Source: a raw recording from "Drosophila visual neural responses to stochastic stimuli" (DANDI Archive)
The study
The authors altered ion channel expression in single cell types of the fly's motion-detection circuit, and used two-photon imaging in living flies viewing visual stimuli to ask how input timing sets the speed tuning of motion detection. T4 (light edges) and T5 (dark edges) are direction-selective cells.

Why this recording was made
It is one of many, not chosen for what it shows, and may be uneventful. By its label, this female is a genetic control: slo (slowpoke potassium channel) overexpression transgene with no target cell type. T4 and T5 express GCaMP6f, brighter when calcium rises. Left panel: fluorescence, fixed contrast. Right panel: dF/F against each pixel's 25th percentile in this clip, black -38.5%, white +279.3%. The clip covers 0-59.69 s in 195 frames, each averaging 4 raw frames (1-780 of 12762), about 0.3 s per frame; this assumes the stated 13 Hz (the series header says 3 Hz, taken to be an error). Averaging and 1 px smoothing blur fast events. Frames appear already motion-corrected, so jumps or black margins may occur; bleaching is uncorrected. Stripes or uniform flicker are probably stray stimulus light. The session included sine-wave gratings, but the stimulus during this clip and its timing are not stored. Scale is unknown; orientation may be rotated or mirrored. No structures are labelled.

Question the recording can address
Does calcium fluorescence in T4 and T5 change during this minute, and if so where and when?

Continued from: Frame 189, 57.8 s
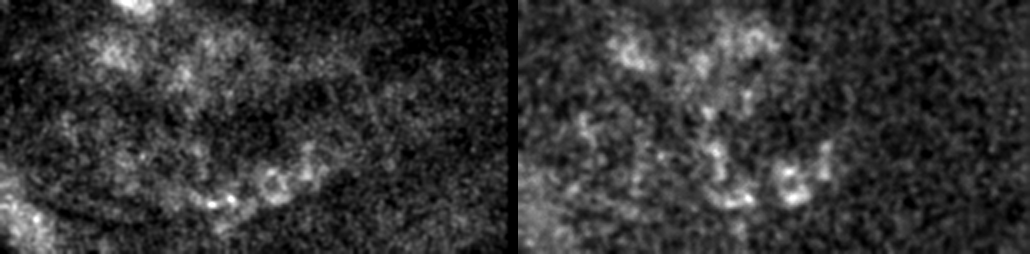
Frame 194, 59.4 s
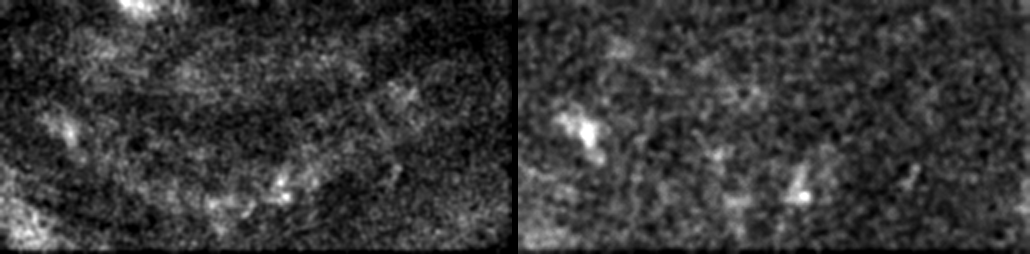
Calcium entry advances one group farther inward through the lower T4/T5 neurites, then gives way to a new response on the leading side. The short process beyond the ring grew into a cluster of swellings by 58.2 s, and both groups peaked at 58.5 s. The nearer group faded first, leaving the farther one as a bright loop at 58.8 s that had nearly gone by 59.1 s. Staggered input ending first in the nearer cells, then calcium clearance, would explain this, while the upper groups weakened without clearly following it.

The broad response again fades within about two seconds of onset. A side patch then rose from 59.1 s and was strong by 59.4 s, and a swelling in the nearer lower group brightened again. The side patch fires about 2.5 s after this onset, close to the delay at which the same patch opened the first inward sweep at 10.5-10.8 s. In the 32.6 s episode it instead came last, at the end of the outward sweep. A new edge arriving on the leading side is therefore plausible, though one patch cannot establish its direction. The weak streak on the far side may be a brief local signal or tissue entering focus.

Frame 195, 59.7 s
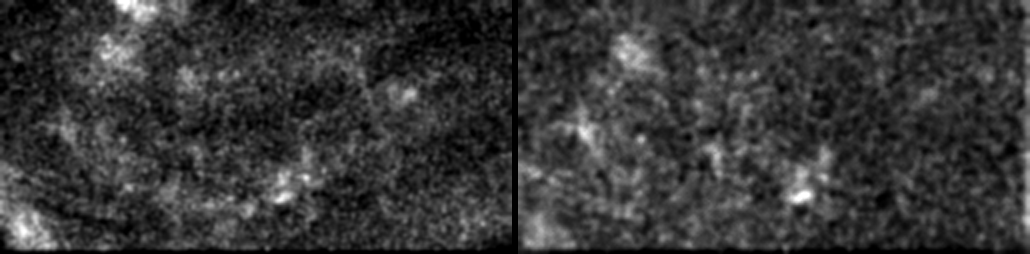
Calcium is passing from the side T4/T5 neurites to the outer upper group, so a new inward sweep is probably starting as the clip ends. The side patch has dimmed to a thin, branched profile while the upper patch, only faintly raised at 59.4 s, is now clearly brighter. The same step, with the same delay of about 0.3 s, opened the inward sweep at 10.8-11.1 s, and it comes at nearly the same interval after the onset of the bright phase; the reverse order closed the outward sweep at about 35 s. One step cannot establish a full pass, and the lower swelling, still bright beyond them, does not fit a single front.

The side patch lost much of its signal within 0.3 s, as it did after its earlier turns, which fits input moving on and calcium clearing. The weak far-side streak vanished.

Over this minute, T4/T5 calcium changed in brief, local episodes that followed a repeating schedule: onsets about 24-25 s apart, and sweeps that crossed the tissue inward twice, then outward twice. Four other control flies share the timing, so a scheduled visual stimulus almost certainly drove most of them, although what was shown is not recorded.

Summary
T4 and T5 cells compare delayed signals from neighbouring points in space. Effective input depolarises them and calcium enters, which GCaMP6f reports. In this genetic control, T4/T5 neurites were mostly at rest, with brief calcium episodes on a repeating schedule. A small arbor was active from 0.3 s and near baseline by 3.7 s. Upper groups on one side rose at about 8.0, 32.6 and 56.9 s, weakly the first time and strongly the next two. After the first onset, calcium swept inward across the tissue at 10.5-13.8 s, ending in thin processes at the far margin, and again at 23.4-25.5 s. After the second, it swept outward at 33.5-35.7 s and again at 45.8-47.7 s. Within each pair, sites that fired twice did so about 12.3 s apart. After the third, calcium spread inward through lower swellings, and a new inward sweep was probably beginning at 59.7 s. Calcium entry as a moving edge reached each group, then clearance and GCaMP6f unbinding, probably explains the transients. A thin process on the leading-side margin held a slower signal while the background was high.

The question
Yes, T4/T5 calcium fluorescence changed during this minute, and the movie answers where and when for most events. Compact swellings and branches rose far above their surroundings in each episode, at times that recur in four other control flies of the study, so most of the activity was almost certainly driven by a scheduled visual stimulus. The sweeps suggest edges crossing retinotopically arranged cells, first in one direction and then in the opposite one. A diffuse background rose at about 8, 33 and 57 s and fell at about 25 and 49 s, by similar amounts over dim and bright tissue, as stray light from a brightening and darkening screen would. If so, the first sweep of each pair came with a light edge and the second with a dark one, which should favour T4 and T5 in turn (PMC7069908). That remains an inference: the stimulus is not stored, and without layer labels or separate markers the movie cannot show in which layer, or whether T4 or T5, responded. The arbor at 0.3-3.7 s has no identified cause. Part of the weak, diffuse dF/F is probably added light, not calcium. One control clip says nothing about slowpoke's effect.

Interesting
1. Calcium swept inward at 10.5-13.8 and 23.4-25.5 s but outward at 33.5-35.7 and 45.8-47.7 s, with about 12.3 s between paired sweeps. This is probably retinotopic recruitment by edges moving in opposite directions. Confidence is high for the order and its link to the stimulus, and low for which contrast drove which sweep. Light and dark edges with logged timing, imaged in T4-only and T5-only flies, would test it.

2. A thin process along the leading-side margin stayed raised, in place, through each bright phase and faded as the background fell, while most groups fired for about a second. It might carry a sustained response to light, but its identity is unknown and confidence is low. Single-cell labelling, full-field light steps without motion, and a stable red reference to exclude added light would resolve this.

3. Upper and lower groups rose nearly together at 32.9 and 57.2 s, in closely matching patterns, before any sweep. They might share input at the stimulus start or belong to the same cells. Confidence is high for the coincidence and low for the link. Single-cell tracing and simultaneous imaging of T4/T5 and their inputs, with mapped receptive fields, could distinguish these.

